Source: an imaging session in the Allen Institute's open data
# VIP interneurons in visual cortex warm up to some pictures and dip when the picture changes

Most neurons in visual cortex respond less when a picture is repeated. The VIP interneurons in this mouse grew more active instead, but only for certain pictures. When one of three photographs was flashed again and again, the whole local population climbed for about five seconds. It settled at about four times the level held by four other photographs. A change of picture produced a short burst and then a modest setback lasting a few seconds.

The mouse ran almost without pause, so the cells were spared the switches between rest and running that are their best-known driver. That left two slow processes in plain view: the climb over seconds, and a shift over tens of minutes in which the cells became more active in the blank gaps between pictures.

## The cells and the experiment

VIP cells are inhibitory neurons named for the vasoactive intestinal peptide they make. Other work has shown that they mainly inhibit somatostatin interneurons, which inhibit both the excitatory pyramidal cells and the VIP cells themselves. VIP and somatostatin cells thus form a seesaw. When the VIP side is up, pyramidal cells tend to respond more strongly. Only VIP cells were recorded here, so statements about their partners are inference.

The Allen Institute imaged 44 VIP cells in one plane of primary visual cortex, 175 µm deep in layer 2/3, in a five-month-old female mouse. Seventeen were bright cell bodies. The others were fainter, and some may be dendrites or cells just outside the plane. Activity is given as the percentage by which the calcium indicator GCaMP6f glowed above its baseline, the level in the cell's quieter moments (ΔF/F). Differences between such levels are given in points.

The mouse had been trained to lick when a flashed picture changed. On this day she only watched, without reward, and the eight pictures were ones she had met in just one earlier session. For an hour, a picture appeared for 250 ms, followed by 500 ms of grey. It changed 351 times, usually after ten or more flashes, and 206 flashes were omitted. Five minutes of grey screen came before and after, and ten showings of a 30-second film ended the session. She ran for 99% of the picture hour, at a median of 46 cm/s, covering about 1.6 km.

## Three pictures lift the whole population

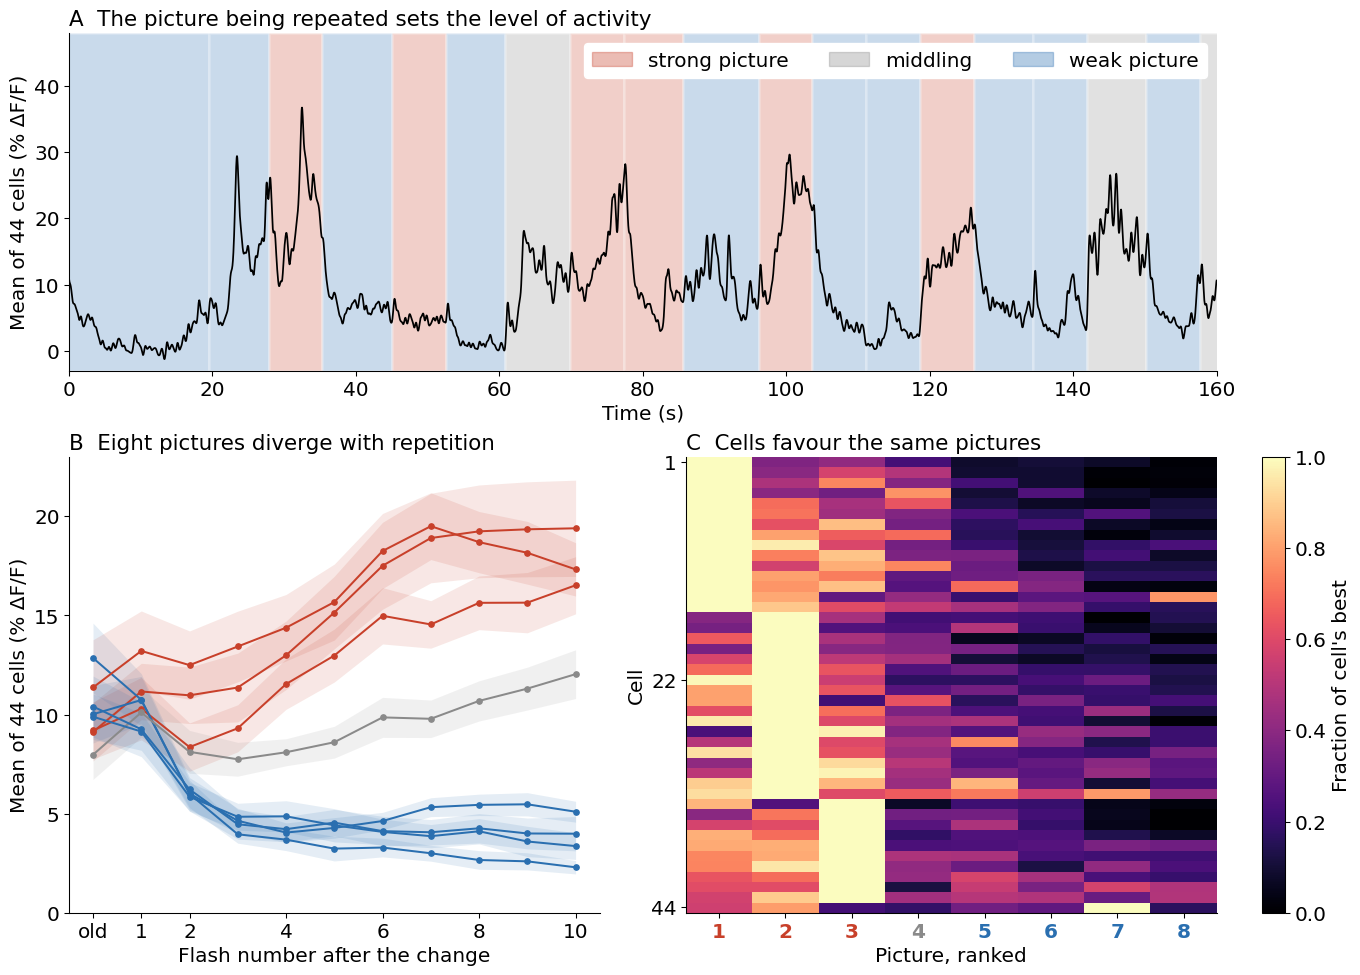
By the sixth to tenth flash, each picture had set its own level of activity. Three "strong" pictures held the population at an average of 18%, four "weak" ones at 4%, and the eighth lay between. Five bright cells supplied over half of that difference, and the median cell sat at 9% against 3%. The population's level outlasted each flash: late in the grey gaps it was still 17% against 3%.

Every cell distinguished the pictures better than chance, and the cells largely agreed. Of the 44, 43 had one of the three strong pictures as their favourite. The preferences of a typical pair correlated at 0.71, and the same three pictures led in both halves of the hour. Yet the cells were not copies of one another. They divided 18, 15 and 10 among the three favourites, often narrowly, and their joint pattern told those three apart in 98% of held-out sequences. Nor was the climb guaranteed: the middle 80% of strong sequences reached anywhere from 7% to 31%.

Behaviour did not account for this. The mouse ran at 44 cm/s during strong pictures and 46 cm/s during weak ones, and her pupil differed by less than 1%. Picture identity predicted 41% of the variation between held-out sequences. Speed, pupil, gaze, brain motion and elapsed time together predicted none. The contrast survived full subtraction of the surrounding tissue's glow and was as clear in the bright cell bodies alone (34% against 7%).

The weak pictures seem to be suppressive, since they held 39 of the 44 cells below their level on the opening grey screen. VIP cells are known to favour low contrast and to be suppressed by high contrast, which recruits somatostatin cells (Millman and colleagues, 2020). A reasonable guess is that each picture tips the local seesaw according to what it places in this patch of the visual field. Neighbouring VIP cells would then share a preference because they share their inhibition. The pictures were not available to test this.

## The cells climb slowly and fall quickly

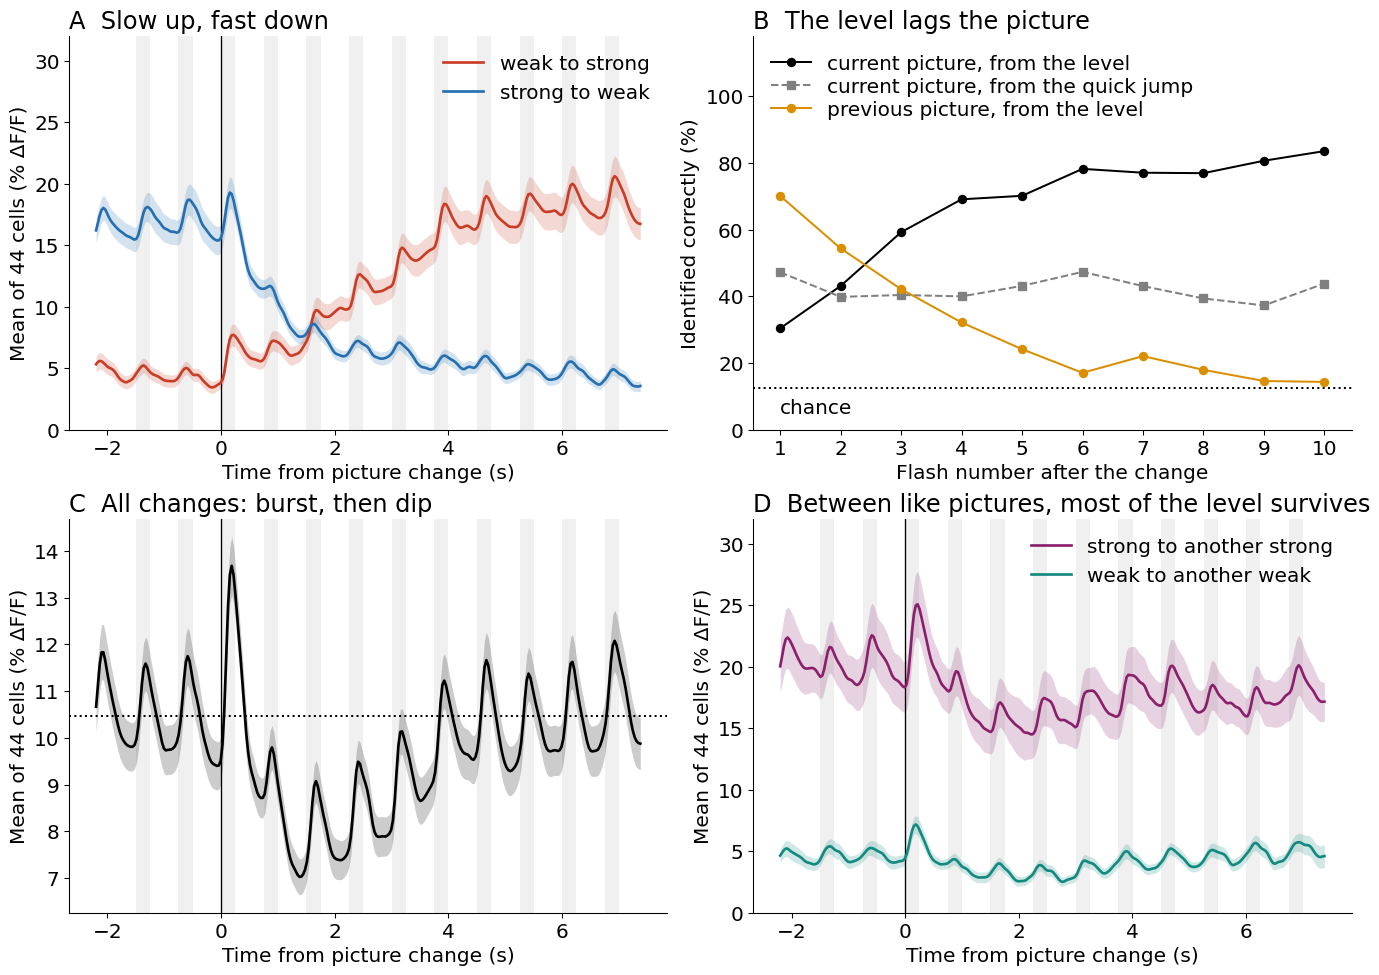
After a switch from a weak to a strong picture, the population took about 2.6 seconds to get halfway to its new level (95% interval 2.0 to 3.2). After the opposite switch it fell halfway in 0.9 seconds (0.8 to 1.1). What climbed was the sustained level. The quick jump at each flash was largest on the first and stayed near 3 points from the third to the tenth.

The cells' calcium level therefore lagged behind the screen. On the first flash of a new picture, the pattern across cells identified that picture 30% of the time, against a chance rate of 12.5%. It identified the previous picture 70% of the time. Accuracy for the new picture reached 69% by the fourth flash and 84% by the tenth. The cells were not blind at first, however: the quick jump, taken alone, gave 47% on the first flash and did no better on later ones.

Calcium could simply be piling up from flash to flash, but it cleared too quickly for that to be the whole story. The extra signal after an omitted flash halved in about 0.3 seconds, and only a fifth remained one flash later. The indicator does exaggerate high firing rates, so the true asymmetry may be smaller than it looks.

Heintz and colleagues (2022) found that VIP cells grow more responsive over seconds of continuous high-contrast stimulation, while most somatostatin cells fade. This session shows a similar growth that bridges half-second blanks and depends on the picture. One possible mechanism is that inhibition wears down with repetition, and that VIP cells speed their own release by suppressing their suppressors.

## Each change brings a burst and then a setback

The first flash of a new picture raised the population by 4.2 points, against 1.7 for the last flash of the old one. The increase was reliable in 33 cells. Then the cells went quieter. Over the second to fourth flashes, activity was 22% lower than the average of the settled levels before and after (interval 17 to 27%). It recovered by about the seventh flash. Thirty-seven cells dipped reliably, and none did the reverse.

Some of this dip follows from falling faster than climbing, but it was more than a passage from one level to another. It appeared when one weak picture replaced another (35% lower) and, less certainly, when one strong picture replaced another (14% lower). The mouse slowed briefly by about 1 cm/s after changes, perhaps a trace of her training. But the dip was still 20% on the 152 changes at which she did not slow.

The setback did not return the cells to the bottom. When one strong picture replaced another, the population slipped only from 20% to 16% before settling at 18%, far above the 4% of the weak pictures. The build-up may pass from one picture to the next, or the old picture's tail may overlap a fresh climb; the 37 such changes cannot tell these apart.

A plausible account of the burst and dip is that a new picture arrives through fresh, unadapted pyramidal cells. These would excite VIP cells at once, giving the burst, and also recruit somatostatin cells, giving a suppression that fades as the picture repeats.

## Some cells follow the flash and others fill the gap

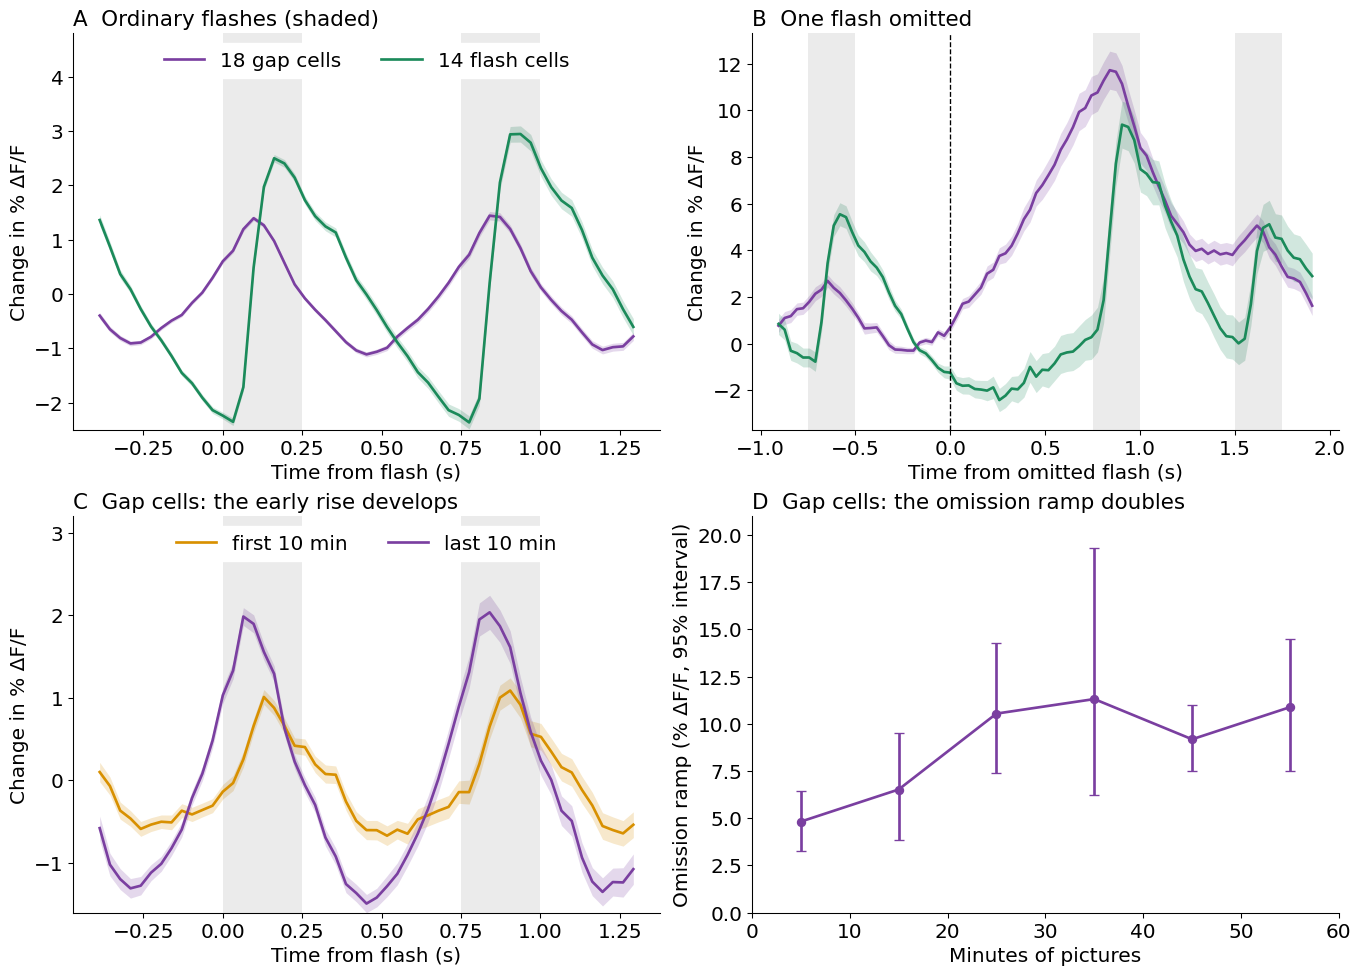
Within each flash cycle, the cells took turns. Fourteen "flash cells" jumped when the picture appeared, reaching half height at about 100 ms and peaking near 180 ms. They then declined through the gap. Eighteen "gap cells" began to rise about 200 ms after the picture vanished and kept rising until about 100 ms into the next flash. The other twelve lay between, so these are the ends of a continuum. Each cell kept its place on it, with a rank correlation of 0.97 between interleaved halves of the data.

When a flash was omitted, the gap cells just kept climbing, gaining 8.5 points by the end of the long blank. In all, 29 cells ramped reliably, including 17 of the 18 gap cells. Flash cells on average stayed flat, then answered the returning picture with nearly twice their usual jump. The more a cell rose in ordinary gaps, the more it ramped in omissions (rank correlation 0.84).

The ramp was under way before the missing flash was due, and it showed no clear step at that moment. It looks more like recovery from the last picture's suppression than like surprise. Nitzan and Buzsáki (2025) reached the same view of visual cortex from spike recordings in this task.

The two groups ranked the eight pictures almost identically (correlation 0.99). This suggests that a shared slow input sets the level, while each cell's own balance of fast excitation and inhibition sets its timing. One caution is that only 5 gap cells were bright, against 10 flash cells. Fourteen of the 18 kept their rise when all surrounding glow was removed.

## Over the hour, activity moves into the gaps

Garrett and colleagues (2020) showed that VIP cells are driven by novel pictures but ramp between familiar ones, by comparing separate sessions. Here, on the second day with these pictures, the population moved from the first pattern towards the second within one sitting.

In the first ten minutes, only 3 cells rose reliably during ordinary gaps. In the last ten minutes, 17 did, and 43 of the 44 had shifted in that direction. The gap cells' omission ramp doubled, from 4.8 points in the first ten minutes to 10.2 after the twentieth minute, and then held steady. Meanwhile the flash cells' jump shrank from 16 points in the first minute to 7 in the second and 4 after the twentieth. The difference between strong and weak pictures barely changed.

The mouse ran more slowly early on, but the ramp still doubled at matched speeds. Fading of the indicator would not shrink one response while enlarging another, and slow drift in a cell's brightness did not predict its shift. The clocks did not drift either, since four crisply responding flash cells kept their latency of about 92 ms from early to late.

Growing familiarity is the attractive reading. It would mean that the novel-picture pattern outlasts a first session, or returns after it, and then wears off within about twenty minutes. But the pupil widened steadily by about a quarter over the hour, too closely tied to elapsed time to be separated from it. A slow change in arousal or in the light reaching the retina could also produce the shift, as could adaptation to any long stream of flashes.

## A blank screen releases the cells

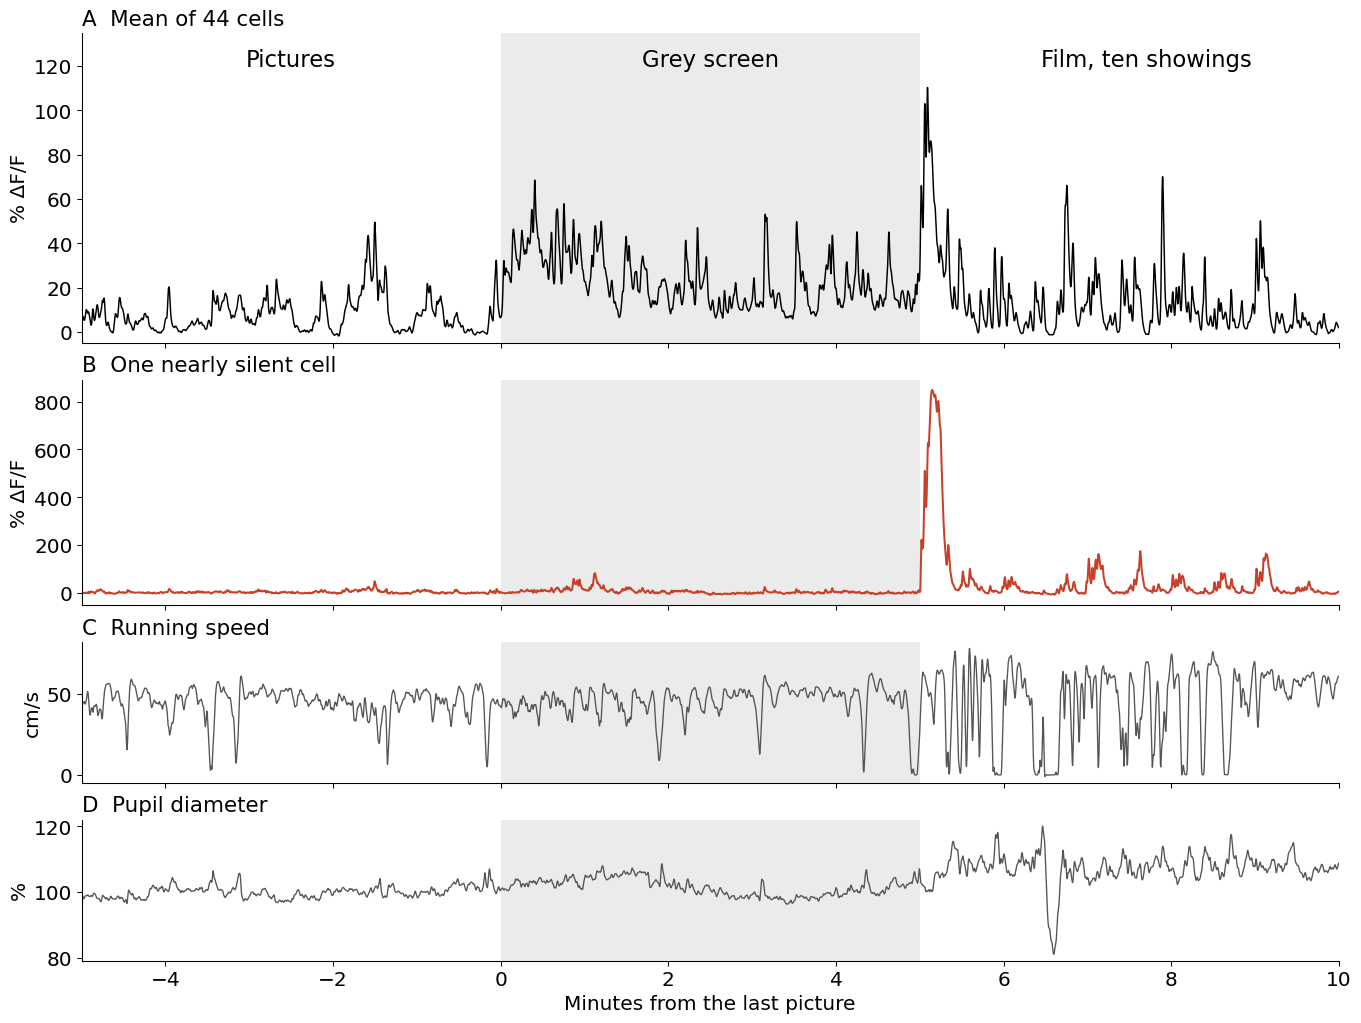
When the pictures ended, the population rose from 7% in the last minute of flashes to 36% in the first minute of grey. The busiest minute of the picture hour had averaged 22%. Forty-two cells rose, flash cells and gap cells alike, while running speed stayed at 44 cm/s and the pupil changed by under 2%. After two minutes, activity settled near 18%, about the level held by the strong pictures.

This happened only once, but it fits the idea that the picture stream was, on balance, holding these cells down. The overshoot may be a rebound from an hour of inhibition. The start of the pictures had a different effect and split the population: gap cells fell from 16% to 7%, while flash cells leapt from 8% to 45%.

With nothing to look at, the cells still rose and fell together. A typical pair correlated at 0.23 on the opening grey screen and 0.35 on the closing one, against zero when their traces were shifted in time. During the pictures, fluctuations around the average response correlated at 0.34. The same pairs tended to be the most tightly linked with and without pictures (pattern correlations 0.46 and 0.44, well beyond chance).

The coupling thus existed before the day's first picture, probably through common input or the electrical junctions known to link VIP cells. Shared background glow contributes too: removing all of it lowered the two grey-screen values to 0.10 and 0.28.

## Beginnings recruit cells that are otherwise quiet

The film's first showing drove the population to an average of 46%, with a peak above 100%. The nine identical showings that followed averaged only 3 to 15%, and 35 cells were most active on the first. The only larger surge, to about 150%, came in the first 20 seconds of the recording, when what the screen showed is uncertain. Surges were not confined to beginnings, though: one reached about 80% a quarter of an hour into the pictures.

One bright cell stood out. It had reached about 340% in the opening surge but never exceeded about 80% during the picture hour. As the film began, it rose to about 850% and stayed above half that height for 12 seconds, then never came close again. A second cell marked the start of the pictures, averaging 75% in the first minute and 4% after the twentieth. A third was the population's lone dissenter. It was the only cell to favour a weak picture, and it responded twice to each flash, peaking about 160 ms after onset and again about 110 ms after offset.

The first two cells suggest that some VIP neurons keep most of their range for a change in the kind of stimulation. Acetylcholine is known to excite VIP cells and could supply such a signal, but that is a guess from single events. The mouse had also just resumed running after a brief stop when the film began.

Her only long stop, ten seconds during the film, gives a glimpse of the opposite state. Her pupil shrank by a fifth and the population fell to its baseline, although the same scene gave 5 to 31% on the other repeat showings. Equally deep lulls also occurred while she ran, however. Shorter stops had no consistent effect, and during the picture hour speed and activity were unrelated (correlation −0.01).

## What this suggests about the circuit

In this one aroused, running mouse, VIP activity depended on which picture was present, how many times it had just been repeated, and how long the session had lasted. She rested too little to show how much these cells need arousal, but while she ran, the picture predicted their level far better than her behaviour did. If they release pyramidal cells from inhibition as they do elsewhere, this patch of cortex turns its gain up over seconds for some scenes and keeps it low for others. It turns the gain down a little for a few seconds after a change of picture, and up sharply when the pictures stop or a film begins.

